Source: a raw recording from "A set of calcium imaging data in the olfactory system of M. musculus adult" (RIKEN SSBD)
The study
Two-photon calcium imaging in living adult mice of sensory neurons, their axon terminals in olfactory bulb glomeruli, and mitral/tufted cells, comparing activity during nasal airflow (natural breathing, artificial sniffing or continuous flow) and during odors at several dilutions.

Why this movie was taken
It is one recording of many in a collection across airflow conditions, odors and dilutions. A tracheotomized mouse receives artificial sniffing (inferred, one cycle per 0.6 s) and guaiacol 1:1000 (inferred from the file label) for 12 s. Odor onset, about 55 s, is inferred from this trial series, not recorded. GCaMP3 (brighter when calcium rises) is in mitral/tufted cells, inferred to be dendrites in glomeruli. Both panels show the same 497 x 24 µm strip. Top: gray fluorescence, fixed contrast. Bottom: blurred dF/F against the 48-53 s mean: black no change, red +30%, yellow +80%, white +150% or more, blue -25%, cyan -50%. Each of 265 frames averages 3 scans, 0.106 s apart, covering 48.0 to 75.9 s of an 81 s recording. No motion or bleaching correction; no structures are labelled.

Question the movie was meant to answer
Does calcium in mitral/tufted cells change with the odor or the sniff cycle, and if so where along the strip and when?

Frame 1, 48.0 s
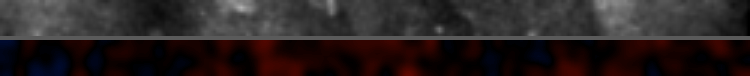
The strip crosses the input layer of a living mouse's olfactory bulb, where mitral and tufted cells spread their apical dendrites, probably as tufts inside glomeruli. GCaMP3 in these output neurons brightens when calcium enters during synaptic excitation and spiking. Its resting signal here is a hazy, uneven neuropil: broad brighter patches, probably dense tufts, separated by dimmer gaps that may be vessels or glomerular borders, plus a few compact bright spots that could be dendrites in cross-section or small cell bodies.

From other work, each glomerulus collects axons of sensory neurons expressing one receptor type and excites its own mitral and tufted cells, while periglomerular and other interneurons inhibit them. Airflow alone can drive some sensory neurons, which respond to mechanical pressure as well as odor, so sniffing may pace these cells before any odor arrives. Guaiacol, expected near 55 s, will test which dendrites gain or lose calcium beyond that rhythm.

At present the cells are in their pre-odor state. Calcium lies close to the baseline mean, with weak, patchy rises over the middle of the strip and slight deficits toward one end. These could be ongoing or sniff-driven activity, but noise or slight tissue movement could produce them too, and one frame cannot reveal a rhythm.

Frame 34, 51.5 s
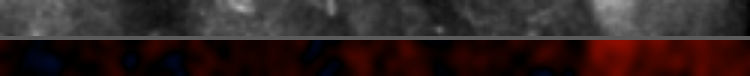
The mitral/tufted dendrites at the far end of the strip, in the brightest neuropil patch and the dimmer tissue beyond it, are already following the artificial sniff before any odor. Their calcium swings together every 0.6 s, from about 10% below the baseline mean to about 10% above it, without missing a cycle; 51.5 s catches one peak and 51.2 s the trough before it. Each airflow pulse probably pushes sensory neurons of the matching receptor type, and calcium is largely cleared before the next pulse. In other work, respiration-locked bulb activity without odor is attributed mainly to sensory neurons responding to nasal pressure (PMC8007577).

The rhythm fades across about 10 µm where the bright neuropil begins, and landmarks elsewhere do not move with it, so airflow drive confined to one or two glomeruli is likelier than tissue movement. Mid-strip dendrites show the same rhythm at about a third of the size, peaking roughly 40 ms later, so airflow reaches them too, but weakly. The branching tissue between mid-strip and the far end barely responds.

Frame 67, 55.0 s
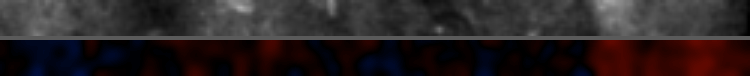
The far-end mitral/tufted dendrites keep the same sniff rhythm and nothing is added to it, so no guaiacol response is visible yet. Their calcium peaks near +10% and falls to about -10 to -12% in every 0.6 s cycle, with no drift in the cycle mean; 55.0 s lies on one of these rises. A steady swing of this kind fits repeated mechanical drive by the ventilator better than spontaneous bursting, which should wander in timing and size.

Mid-strip dendrites follow with about ±4%, only 30-40 ms behind, so these two territories ride the same airflow phase rather than alternating. The tissue between mid-strip and the branching dendrites behaves differently: it dips a few percent around 52 s, rises near 52.7 s and dips again around 54 s, on a time scale of several sniffs. This is probably weak ongoing activity or network noise not locked to the airflow, although slight tissue movement could contribute. Near-end and branching dendrites stay within about 3-5% of baseline.

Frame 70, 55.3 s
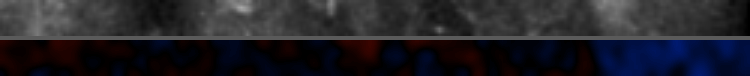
The mitral/tufted dendrites at the far end lose calcium together within about 0.2 s, the ordinary falling phase of one airflow cycle. The block peaks near +8-11% at 55.1 s, with the tissue beyond the bright patch starting down slightly first, and reaches about -7% by 55.3 s. More than ten earlier cycles fell in the same way inside the same sharp border and reached lower still, so this dip is the trough of the rhythm and gives no sign of guaiacol-evoked inhibition. Values below baseline arise simply because the reference averages peaks and troughs together.

Mid-strip tissue rises by about 5% at 55.1 s and is back to baseline by 55.3 s, a little behind the far end, as in earlier cycles. Excitation from one sniff has therefore ended and calcium is being cleared everywhere that follows airflow. Landmarks hold position, so sideways drift is unlikely.

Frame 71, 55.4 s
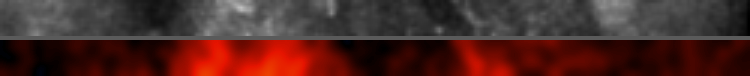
The mitral/tufted dendrites of a broad mid-strip region switch on together within about 0.1 s, probably because a sniff delivers a synchronous volley of sensory input to their glomeruli. Their GCaMP3 signal jumps from baseline to about +27% on average, above +30% in places, where previous sniffs moved it by only about ±4%. A narrower territory farther along begins to rise too, while tissue between them stays near baseline, so the drive probably reaches separate glomeruli rather than the whole layer.

The far-end dendrites swing up from their trough to slightly above baseline at the same moment, in step with the preceding airflow cycles. The new response therefore starts on the rising phase of an ordinary sniff, as expected when odor is carried in with the air. Because more than ten odor-free sniffs produced nothing comparable in mid-strip, a first guaiacol-laden inhalation is the likeliest cause. Fine landmarks hold position, so sideways movement is an unlikely cause.

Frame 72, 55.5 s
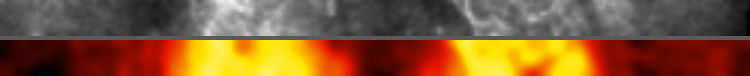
The mitral/tufted dendrites of two separate territories are now strongly excited, most likely by the first guaiacol-laden sniff. In 0.1 s GCaMP3 climbs from about +30% to roughly +80-100% across the mid-strip region, far above any airflow-paced rise in the frames examined. In the second territory, fine branching dendrites stand out from the haze as they fill with calcium. The narrower active area of the last note was only its leading part: tissue then barely above baseline has caught up, so input or spiking there probably builds slightly later.

The second territory ends at the sharp border of the far-end block, where calcium stays only modestly raised, and tissue between the two territories also lags. That border therefore probably separates glomeruli with different receptors: the far end follows airflow but has not responded strongly to this odor. A focus shift could sharpen the dendrites, but hardly double the signal within such borders. Repetition on later sniffs would strengthen the odor interpretation.

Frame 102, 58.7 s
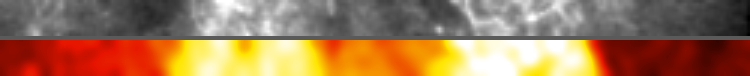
The mitral/tufted dendrites have moved from a first burst into a sustained response paced by sniffing, which strengthens the case for guaiacol over a single strong breath. Both strong territories peak by the second odor sniff, near 56.2 s, at about +135% in mid-strip and +145% in the branching dendrites, with the brightest branches beyond +150%. They then swing by roughly 50% every 0.6 s, nearly in step, without building further; mid-strip peaks ease to about +120%. Each inhalation probably reloads the same receptors while calcium only partly clears between sniffs.

The tissue between them is recruited later, reaching about +50% by 55.9 s and +64% at 56.6 s, and its weaker modulation peaks as both neighbours dip, so its input or inhibition is probably timed differently. Near-end dendrites take a small step to about +15-30%, hold for nearly 3 s, then start to climb.

The far end keeps its rhythm behind the sharp border, but its whole cycle is lifted: peaks reach about +29% at 55.7 s and decline toward +15%, while troughs sink from about +12% to baseline by 58.4 s. This fits weak odor excitation fading over several sniffs, added to airflow drive; scattered light from its strong neighbour could contribute.

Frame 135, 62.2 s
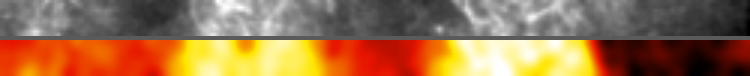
The mitral/tufted dendrites are now redistributing a sustained guaiacol response. Near-end dendrites are slowly recruited, from about +20-30% to +45-50%, while tissue between the strong territories falls from about +55% to +30%. Both trends run through many sniff cycles, so they are not a by-product of sniff phase.

The strong territories barely change: mid-strip still swings between about +60% and +110%, the branching dendrites between about +85% and +135%, each easing by only several percent. Near-end dendrites have also begun a sniff modulation that peaks when mid-strip is near its trough, so light scattered from mid-strip cannot explain their gain. Less sensitive receptors gathering odor over successive sniffs or slow lateral excitation could recruit them; in other work, glutamate input to mitral/tufted dendrites itself shows slowly facilitating responses to odor (PMC8059884). Between the territories, receptor adaptation or growing interneuron inhibition could reduce drive.

Far-end calcium keeps the 0.6 s rhythm while its whole envelope sinks, with peaks falling from about +14% to +7% and troughs from baseline to -5%. The early lift is therefore fading, but sniff pacing is intact.

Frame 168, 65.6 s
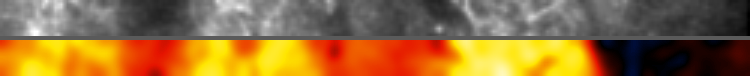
The mitral/tufted dendrites are still adding new territory to an otherwise steady guaiacol response. Near-end dendrites climb from about +45-50% to an average near +60%, with peaks of +65-75%, while the strong territories lose only a few percent: mid-strip peaks stay near +100% and the branching dendrites' peaks slip from about +134% to +127%. Apparent collapses and recoveries of mid-strip and branching calcium between moments half a sniff apart, between about +60% and +100% in mid-strip, are the sniff cycle itself, as each inhalation reloads the dendrites and calcium partly clears.

Near-end dendrites now swing by about 12-15% per sniff, peaking about 0.3 s after mid-strip, almost opposite in phase. Later-arriving odor or slower receptors could delay their input; inhibition driven by the early territories could also carve this timing. Tissue between the strong territories rises from about +30% to +38%, so its earlier fall was not lasting adaptation.

Far-end calcium still follows every sniff, from about +5% down to -8 to -10%, and its mean is back near the pre-odor level. The swing is roughly a quarter to a third smaller than before odor, which allows weak suppression of airflow drive or fewer available receptors, but not silence.

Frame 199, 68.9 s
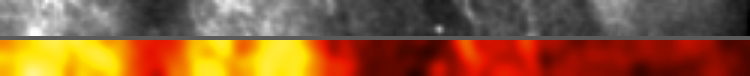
The mitral/tufted dendrites lose their odor-laden sniffs just after 67 s, the expected odor offset, and different territories leave the response in different ways. The last full sniff peak comes at about 67.0 s; the next one, near 67.6 s, barely lifts the strong territories. The branching dendrites then fall from about +75% to below +30% by 68.4 s, probably because sensory drive stops and calcium is cleared. The tissue between the strong territories instead climbs to about +53% at 67.8 s before dropping below +15% by 68.8 s.

Mid-strip dendrites collapse to about +27% at 67.9 s, then rebound to near +80% within about 0.8 s, too soon and too strongly for leftover odor signal. Near-end dendrites meanwhile rise to about +75-90% and stay there. Release from inhibition or a receptor-specific off response could explain both; in other mice, mitral/tufted dendrites show off responses, attributed tentatively to release from odor-evoked inhibition (PMC13066794). Because near-end and mid-strip calcium move in opposite directions during the collapse, a shared focus shift is unlikely.

The far end never misses a cycle. Its peaks, about +6% in late odor, grow to +13%, +21% and +25% over the three sniffs from 67.6 s, while the trough at 68.0 s still reaches -12%. Airflow drive therefore strengthens there as soon as odor drive ends, which argues against bleaching and is consistent with release from suppression.

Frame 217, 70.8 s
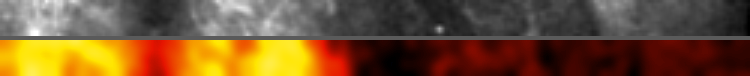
The mitral/tufted dendrites have now separated into territories that keep responding and territories that shut down after the inferred odor offset. Near-end and mid-strip dendrites hold near +75-85%, while calcium in the branching dendrites drains from about +25% to +10-15% and the tissue beside them settles within several percent of baseline.

Because GCaMP3 clears from the branching dendrites, slow indicator decay alone is unlikely to sustain the plateau; continued firing or synaptic input probably does. Lingering guaiacol could provide it, but the branching dendrites responded early and most strongly, so they would have to be adapted or inhibited. An off response or self-sustained excitation within glomeruli also fits. Mid-strip's sniff swing has shrunk from about 50% to 13%, and it now peaks when the far end is low, whereas during odor the two rose together. Its drive has thus become mostly tonic, with each airflow pulse followed by a small rise late in the cycle or interrupted by a brief dip; airflow-driven inhibition is one possible cause.

The far end swings every 0.6 s from about -5% to +25-29%, a larger rhythm than before odor. Sniff locking there is plain, and it has come out of the odor stronger.

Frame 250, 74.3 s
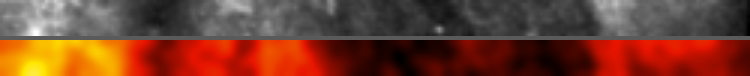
The mitral/tufted dendrites that outlasted the inferred odor offset are now winding down at different rates, while the far end keeps a steady airflow rhythm. Averaged over the sniff cycle, mid-strip calcium falls smoothly from about +70% to +45%, whereas near-end dendrites slip from about +75-80% to +60-70%. The branching dendrites cleared in about 1 s, much faster than mid-strip's several-second decline, so that decline probably reflects waning input or firing rather than GCaMP3 decay alone. Fading guaiacol or an off response could both explain it. Because the two plateaus come apart, a single shared excitatory state is unlikely.

Far-end calcium peaks at about +27-29% in every sniff and returns to about -1 to -4% between sniffs, with no trend in peaks, troughs or mean. Any recovery from odor suppression is therefore already complete. Mid-strip swings against it: its calcium is highest near the far-end troughs and lowest near the far-end peaks, and this modulation grows slightly to nearly 20% as the plateau sinks. The sniff is still shaping both territories, but with nearly opposite timing.

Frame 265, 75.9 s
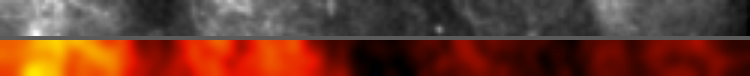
The far-end mitral/tufted dendrites go on swinging with the 0.6 s sniff. Their calcium peaks near +30% at 74.2, 74.9 and 75.5 s and falls slightly below baseline at 74.6, 75.2 and 75.8 s, always behind the same sharp border. Each airflow pulse probably drives sensory input, and calcium clears before the next.

Mid-strip dendrites swing the opposite way on every one of these cycles. They rise to about +53%, +45% and +43% as the far end bottoms out and fall to about +30% as it peaks. A focus change shared by the field should not move neighbours in opposite directions so regularly, so this is probably neural timing. Airflow may inhibit these tonically active cells, through interneurons driven by other glomeruli, or their own input may arrive later in the cycle.

Mid-strip is still slowly declining, to a cycle average near +40%, and near-end dendrites hold at about +50-70%. Both therefore remain active almost 9 s after the inferred offset, probably through lingering guaiacol or continued network excitation. The branching dendrites stay near baseline.

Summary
Sensory axons excite mitral/tufted dendrites within glomeruli, and local interneurons probably shape that drive, so neighbouring territories can follow the same sniffs and odor differently. Before odor, far-end dendrites swung about ±10% every 0.6 s behind one sharp border; mid-strip followed weakly, about 40 ms later.

At 55.4-55.5 s mid-strip and branching dendrites switched on within 0.2 s. They peaked near +135-145% at 56.2 s, then swung by about 50% each sniff, declining only slightly. The tissue between joined late. Near-end dendrites climbed slowly to +60%, nearly opposite in sniff phase. The far end kept its rhythm, first lifted to +29%, then sinking back.

After about 67 s the branching dendrites drained within seconds. Mid-strip collapsed to +27% at 67.9 s and rebounded to about +80-85%; the near end reached +75-90%. By 75.9 s mid-strip averaged about +40% and the near end about +60%. Far-end swings became larger than before odor.

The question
Yes to both. For odor, calcium rises abruptly at 55.4-55.5 s and lasts about 12 s, strongest in the branching and mid-strip dendrites, weaker between them, slow at the near end and small at the far end. Three other trials of this field repeat the sequence, with the mid-strip collapse about 12.4 s after each onset, so it is tied to the stimulus.

For sniffing, a 0.6 s rhythm is present throughout: at the far end before, during and after odor, and strongly in mid-strip and branching dendrites during odor. Mid-strip rises with the far end before and during odor, but nearly opposite to it afterward. Without a recorded airflow or odor trace or a blank trial, locking to airflow and guaiacol specificity remain inferred.

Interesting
1. Near-end dendrites respond slowly and outlast the odor by almost 9 s. Lingering guaiacol, an off response or self-sustained excitation could explain this. Slowly facilitating and outlasting glutamate input is known elsewhere (PMC8059884), so imaging sensory terminals in the same glomeruli, with odor measured at the nose, would separate lasting input from bulbar activity.

2. Mid-strip calcium collapses, rebounds within about 0.8 s and reverses its sniff phase. I am confident this is neural, because it repeats across trials while near-end calcium moves the other way. Persistent off responses occur in mouse mitral/tufted dendrites, possibly through release from inhibition (PMC13066794). Varying odor duration should move the rebound with offset; locally blocking GABA receptors would test inhibition.

3. The far-end rhythm never stops, but it shrinks in odor, from about 20-25% to 14-17% peak to trough, and exceeds 30% afterward. This repeats in all four trials. Guaiacol may suppress airflow drive, with rebound. Confidence in the change is high, in the cause low. Blank trials, several dilutions and a calcium-independent reference dye would test it.

